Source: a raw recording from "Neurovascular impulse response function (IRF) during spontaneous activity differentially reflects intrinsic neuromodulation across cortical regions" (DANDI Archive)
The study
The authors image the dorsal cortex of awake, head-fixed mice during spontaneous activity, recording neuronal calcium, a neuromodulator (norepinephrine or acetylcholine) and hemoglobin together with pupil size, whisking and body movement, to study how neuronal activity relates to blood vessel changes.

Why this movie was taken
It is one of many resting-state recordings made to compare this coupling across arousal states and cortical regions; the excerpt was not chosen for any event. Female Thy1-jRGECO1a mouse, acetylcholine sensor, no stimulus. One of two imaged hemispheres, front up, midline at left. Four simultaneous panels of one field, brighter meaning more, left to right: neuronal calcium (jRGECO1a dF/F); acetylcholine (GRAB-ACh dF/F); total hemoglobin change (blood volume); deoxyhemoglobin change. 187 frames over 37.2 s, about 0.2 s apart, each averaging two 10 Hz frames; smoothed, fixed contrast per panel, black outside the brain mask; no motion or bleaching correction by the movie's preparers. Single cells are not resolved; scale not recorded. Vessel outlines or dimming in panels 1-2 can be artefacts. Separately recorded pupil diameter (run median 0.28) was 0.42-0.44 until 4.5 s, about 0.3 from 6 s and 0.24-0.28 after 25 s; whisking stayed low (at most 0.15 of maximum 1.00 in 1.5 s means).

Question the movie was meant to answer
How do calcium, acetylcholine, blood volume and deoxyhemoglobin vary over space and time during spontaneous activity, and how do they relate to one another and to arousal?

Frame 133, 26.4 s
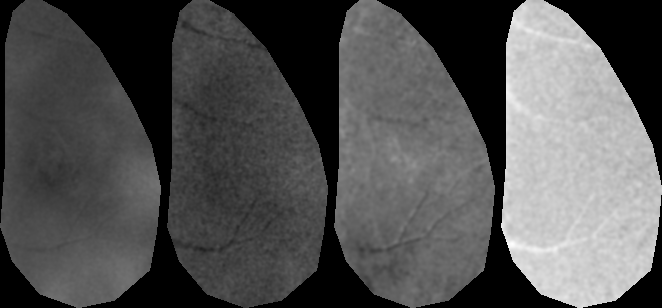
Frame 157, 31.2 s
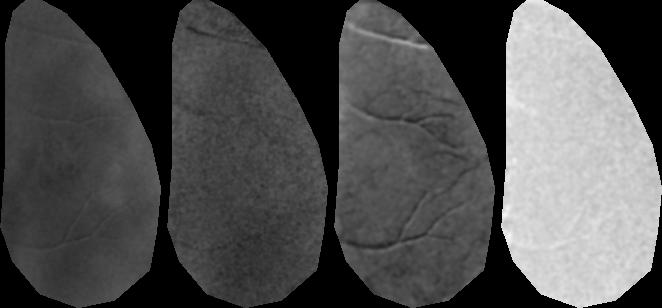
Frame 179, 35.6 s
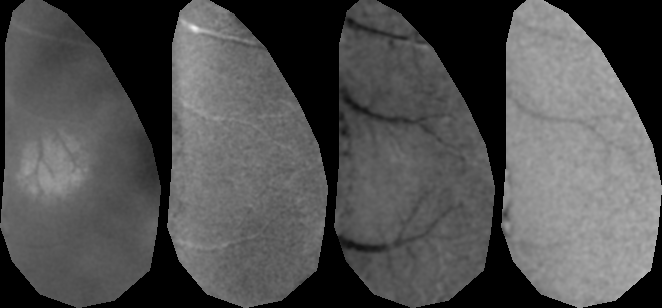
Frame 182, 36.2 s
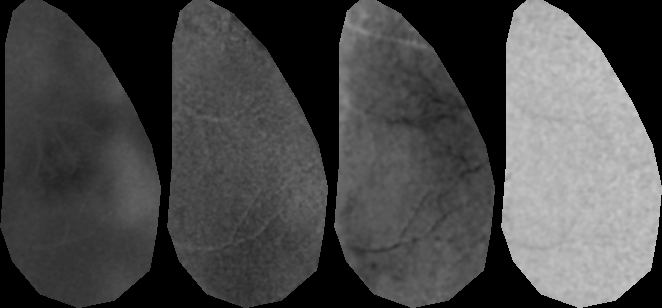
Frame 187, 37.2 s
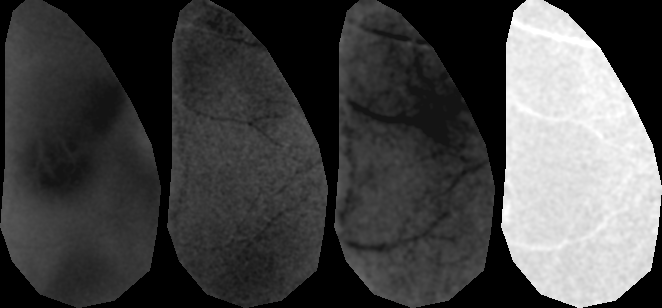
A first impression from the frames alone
Acetylcholine signal rises locally under lateral calcium flares while frontal acetylcholine is low, yet shows no matching patch under stronger central-medial bursts. Seen: at 28.6 s (lateral), 31.8 and 32.8 s (frontolateral) and 36.0-36.2 s (lateral), the GRAB-ACh signal is higher near the flaring neurons while the frontal midline is low or falling. At 0-3, 9.8 and 35.6 s the central-medial calcium is as bright or brighter, but no acetylcholine patch of that shape appears. Inference: calcium bleed-through scaling with brightness should also show the central-medial disc, so simple crosstalk fits poorly. The lateral margin may have its own cholinergic supply, separate from the frontal surges. Established: basal forebrain cholinergic neurons project topographically, so regional release is plausible. Uneven expression, tissue curvature or the hemodynamic correction could still create the asymmetry.

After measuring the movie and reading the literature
Acetylcholine channel follows local nerve activity widely
Small acetylcholine-like glows at the edge of the mouse cortex are real in the images, but in five of six recordings much of the cortex shows the same near-instant link with local nerve activity, so a special supply to the edge is not supported; light leaking from the red calcium sensor is a likely but untested cause.

The first reader noticed that the acetylcholine (ACh) panel glows beside calcium flares at the lateral cortical edge yet looks blank under the brighter central-medial disc, and proposed a separate cholinergic supply for the edge. The test that would settle cause, a ligand-insensitive green sensor, cannot be run on these data.

The patches are real. At 28.6 s the lateral ROI stands 4.0% above its surroundings in calcium and 0.93% in ACh while frontal ACh is low. ACh rose with calcium in 19 of 19 lateral and 15 of 15 frontolateral rises, and by more than 0.15% in 17 and 15, against 8 of 16 at the disc; ACh per unit calcium was 0.163, 0.311 and 0.054. The asymmetry holds, though the disc does have an ACh patch at 0-3 s, lost to the eye in a bright background.

The edge is not special. Posterior-lateral cortex couples more strongly (slope 0.30) and lateral, middle and medial thirds are alike. Five of six movies, from three mice, show local coupling at 0.147-0.178, several times the shift null; the sixth, of uncertain sensor, does not. None of the other movies shows a lateral excess on frame differences, and only the same mouse's clearly does on levels. The disc and the frontal midline are the weak spots.

Cause is inference. Most coupling is at zero lag and persists at 2 Hz: high-to-low gain ratios of 0.70-0.93 in the five movies, where a slow copy with 0.2-0.5 s decay gives 0.49-0.26. The probable instrument paper, PMC11177117, reports an uncorrected 3-9% calcium-sensor contribution at 470 nm. Mixing is therefore the likeliest main source, about 55%.

Several measurements speak against it. Slopes exceed 9%; no one coefficient clears all regions, and regional gains fall by about a third with frequency. An added slow component is favoured in most tiles of four of five coupled movies. Brightness estimated from noise does not explain the disc. My earlier frontal comparison was unmatched: treated like the local signals, frontal ACh shows no coupling, and its raw high-frequency loss is clear in one mouse only.

Processing matters. Averaging two 10 Hz frames can hide a lag well below 0.2 s; widefield imaging sums over depth; both channels share a haemodynamic correction; and each clip is 37 s of a longer run. Averaging alone would not create region-specific coupling, but shared correction or mixing could.

Verdict: real patches, edge-specific supply not supported, mixing probable but unproven. The study's paper was not found.

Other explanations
1. Real, fast local ACh release following nearby activity in many regions: about 30% as main source. For: slopes above published crosstalk; slow part in 4 of 5 coupled movies; frontal ACh autocorrelation falls to 0.38 by 0.4 s, so the sensor can be quick here. Against: most of the coupling is at zero lag and survives at 2 Hz.
2. Separate cholinergic supply of the lateral margin: about 4%. For: edge-versus-disc asymmetry (17/19 against 8/16). Against: posterior-lateral cortex couples more, no consistent lateral excess in other mice.
3. Haemodynamic residue, or the authors' correction applying shared reflectance signals to both fluorescence channels. HbT and HbR regressors do not reduce slopes (0.130 to 0.139, 0.159 to 0.173), so unlikely as main source; it may explain part of the slow tail. Raw data would be needed.
4. Flavoprotein autofluorescence at 470 nm: expected slower (established knowledge); could feed the slow part; not testable here.
5. Motion, saturation, display scaling: motion gives vessel edges; clipping below 1%. Display scaling explains the missed 0-3 s disc patch.

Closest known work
PMC11177117 (opened), nearest: same sensors, mouse line and probably microscope; 3-9% jRGECO1a contribution at 470 nm, variable in time and space, left uncorrected; expects a physiological Ca-ACh correlation as the main cause. Differs: its zero-lag correlation turned negative at 5% and 10% subtraction, whereas local slopes here are 0.12-0.30. Left as new, descriptively: local, region-specific slopes in 5 of 6 excerpts above the stated range, weak at the disc.
PMC10238096 (opened in passages): cholinergic axons share an arousal signal with some heterogeneity; warns that apparent decorrelation can come from reporter limits; not red-green crosstalk.
PMC13251989 (opened in passages): regional ACh differences by photometry, sound and arousal driven.
PMC10661869, Lohani et al. 2022 (tried, not in open collection; title and citations only): closest biological claim, heterogeneous ACh and cortical activity; may already contain local coupling, unread.
PMC7758062 (abstract only): topographic basal forebrain projections.

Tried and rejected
Frontal raw kinetics as proof of sensor slowing: unmatched, clear in one mouse only, dropped as decisive. Rise/fall symmetry: does not discriminate. Noise-based sensor brightness as predictor: weak except other2 (0.71). One mixing coefficient for all regions: fails. Haemoglobin regressors: no reduction. Skewness of global ACh steps: inconsistent between movies.

